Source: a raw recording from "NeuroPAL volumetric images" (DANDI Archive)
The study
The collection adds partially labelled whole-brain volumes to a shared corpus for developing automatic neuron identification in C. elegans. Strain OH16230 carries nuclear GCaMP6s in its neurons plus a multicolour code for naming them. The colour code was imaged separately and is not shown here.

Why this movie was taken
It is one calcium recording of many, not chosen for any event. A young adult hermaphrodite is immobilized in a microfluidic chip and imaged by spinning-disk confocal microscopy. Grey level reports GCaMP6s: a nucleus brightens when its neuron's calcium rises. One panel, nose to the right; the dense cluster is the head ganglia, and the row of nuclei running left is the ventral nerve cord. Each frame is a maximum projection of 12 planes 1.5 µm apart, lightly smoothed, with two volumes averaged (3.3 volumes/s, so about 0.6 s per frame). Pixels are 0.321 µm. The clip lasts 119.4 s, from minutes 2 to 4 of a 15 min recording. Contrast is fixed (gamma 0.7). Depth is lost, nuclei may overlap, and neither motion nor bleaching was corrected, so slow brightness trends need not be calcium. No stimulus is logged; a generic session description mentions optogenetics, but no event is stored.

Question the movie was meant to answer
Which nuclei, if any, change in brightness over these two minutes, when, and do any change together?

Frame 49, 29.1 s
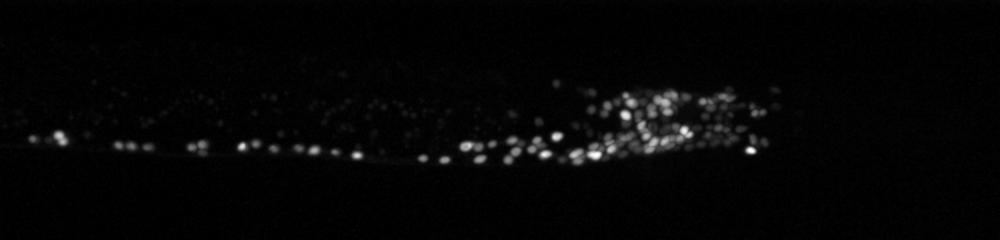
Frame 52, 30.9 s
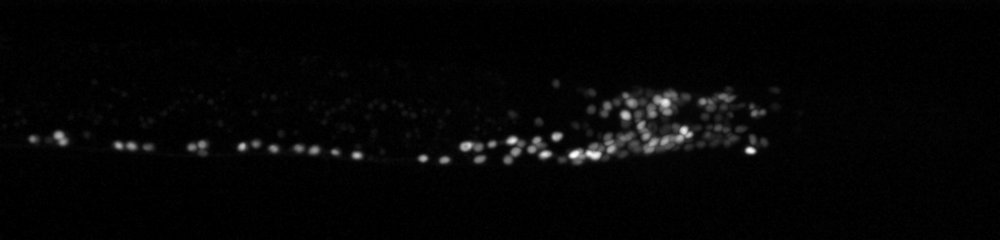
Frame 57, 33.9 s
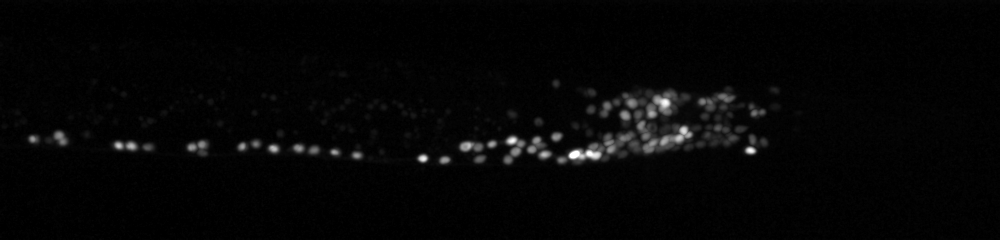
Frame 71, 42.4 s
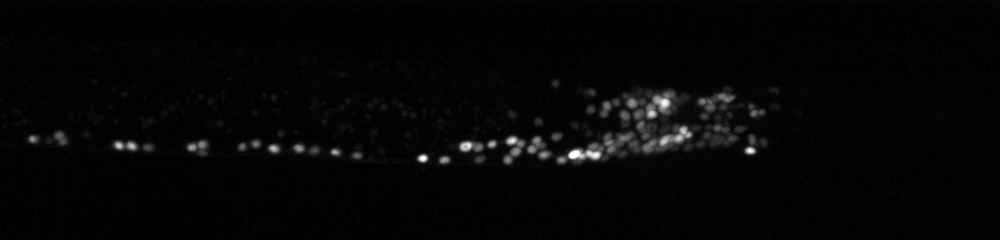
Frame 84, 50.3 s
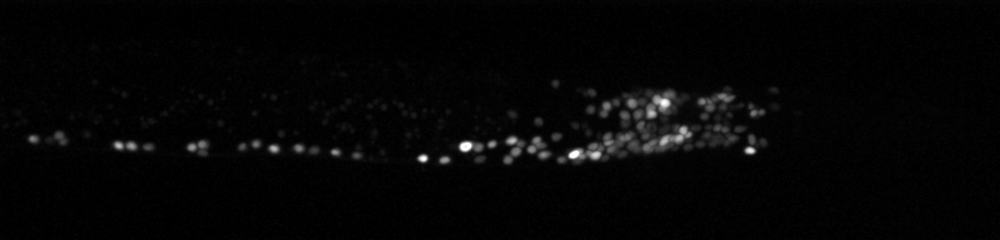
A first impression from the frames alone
One raised-set cord neuron weakens about three seconds before the raised state ends, both times. It begins to dim near 23 s and near 93 s, while the rear dorsal neurons hold until about 26.7 and 96 s. Counted from state onset, its fall comes after about 10 s and then about 7 s; counted to the end of the state, the lead is about 3-4 s and then 3 s. Its decline therefore follows the end better than the start, which argues against simple fixed-time adaptation. Inference: it may read or contribute to the process that ends the state. Saturation of the lower dorsal cell could hide an earlier fall there, but the unsaturated upper cell also falls late.

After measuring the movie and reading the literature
One cord neuron fades before its active group
In an immobilized worm, one of 15 neurons that switched on together began dimming several seconds before the rest in both of two episodes, mostly because its strong opening burst faded, and whether it also signals the end of the episode is untested.

Tests the termination claim needs: many states of varied length in the same named neuron, and silencing or exciting it. Neither can be run here; there are two states (about 15 and 11 s), no names and no perturbation.

What is seen: of 15 nuclei raised in both states, one cord cell falls below 90% of peak at least 2 s before the group's end both times, by 4.1 and 2.6 s. Its slow decline starts at 21.1 and 91.6 s, then it collapses with the others. Two head cells do this in the first state only. The reader's observation stands, except that the upper dorsal comparison cell also sags in the first state.

What drives the shape is inferred. Nuclear GCaMP6s smooths time, so a visible decline may follow an earlier drop in drive. Deconvolution gives an onset burst relaxing half-way by 3.6 s in both states, then a low plateau. With end times limited to the group's, adaptation fits better than a pure end-locked step (BIC 701-704 against 727), and simulated end-step data are correctly recognised in 6 of 6.

Adaptation with one fixed time constant is nevertheless incomplete. An added end-linked step gains 10-19 BIC units, which 0 of 14 pure-adaptation simulations produced; an added onset-linked step gains nothing. Letting the time constant differ between states gains 8-11, about as much in one run and 7 units less in the other. I therefore keep adaptation as the main component and leave a smaller end-linked component open at 20%. My earlier comparison was handicapped by parameter bounds and is withdrawn.

The second worm gives mixed evidence. In its 50 s state, 8 of 8 raised cord cells pass 90% 24-34 s before the end, while the partly saturated AVA-like pair does so 1 and 10 s before. In its 10 s state, 4 of these cells lead by 0.7-3.1 s. The lead is thus not constant, but neither is the delay from onset (4-7 against 14-17 s in those four); the short state may simply end first. Some head cells also fade early, and several cord cells partly rebound. None is matched to the target.

Processing: 0.6 s frame averaging cannot make a lead of several seconds. Maximum projection could hide an overlapping nucleus or depth shift, though the cell is isolated and the shape recurs; raw planes were not available. Display gamma was inverted. The two-minute excerpt limits the count to two states and may flatter the pattern.

Nearest work is PMC7014571, with command-state activity through the cord and SMD peaks at termination. Left as new is one unnamed cell's early fade. The source paper could not be opened.

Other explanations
(1) Adaptation plus a smaller end-linked loss of drive (x0.6 about 5.4 s before the end in the fit), about 20%: statistically tied with or slightly better than variable adaptation; two events cannot separate them. (2) Decline purely end-locked, with no adaptation, about 4%: BIC worse by 23-26. A causal role in termination is untested. (3) Inhibition by a late cell such as (557,136), which turns on near 19 and 93 s, about 3%: order is inconsistent, since it precedes the fitted decline in event 1 and follows it in event 2. (4) Artefact, about 3%: target unsaturated, isolated, drift small.

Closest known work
Nearest: PMC7014571 (opened, passages): immobilized worms, pan-neuronal nuclear GCaMP6f, cord neurons following forward/reverse command states, SMD peaks at reversal termination and SMD silencing prolonging reverse states. Same preparation and kind of state; left as new is only one unnamed cord cell's early fade, seen twice, which the retrieved passages do not mention. PMC7338056 (opened, passages): short-term depression proposed to change reversal-to-turn probability; different cells, 0.9 s constant. PMC5780044 (opened, passages): A-motor neurons oscillate with ~50 s period after premotor and B-motor ablation, only sporadically in glued intact worms; no termination lead found. PMC13661047 (opened, passages): AVA/RME/SMD clusters; nothing on this cell. PMC5364397: search listing only.

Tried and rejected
My first model comparison is withdrawn: the state-end bound (25 s) was hit by the square, end-step and onset-step fits, handicapping them. With free ends adaptation still led the simple models, but less (704.5 vs 717 onset-step, 724 end-step, 732 square), and the nested per-event fit ended worse (741), so those fits had not converged; a square drive with strong indicator saturation and very early ends is thus not excluded by fit alone, but its ends (19.4, 91.1 s) are 5-7 s before the group's. With ends limited to the group's, square is 870. The effective-sample BIC printed in a check is not comparable between models and was not used. Homologue by position in movie 2 rejected: cell 23 is silent in the short state.

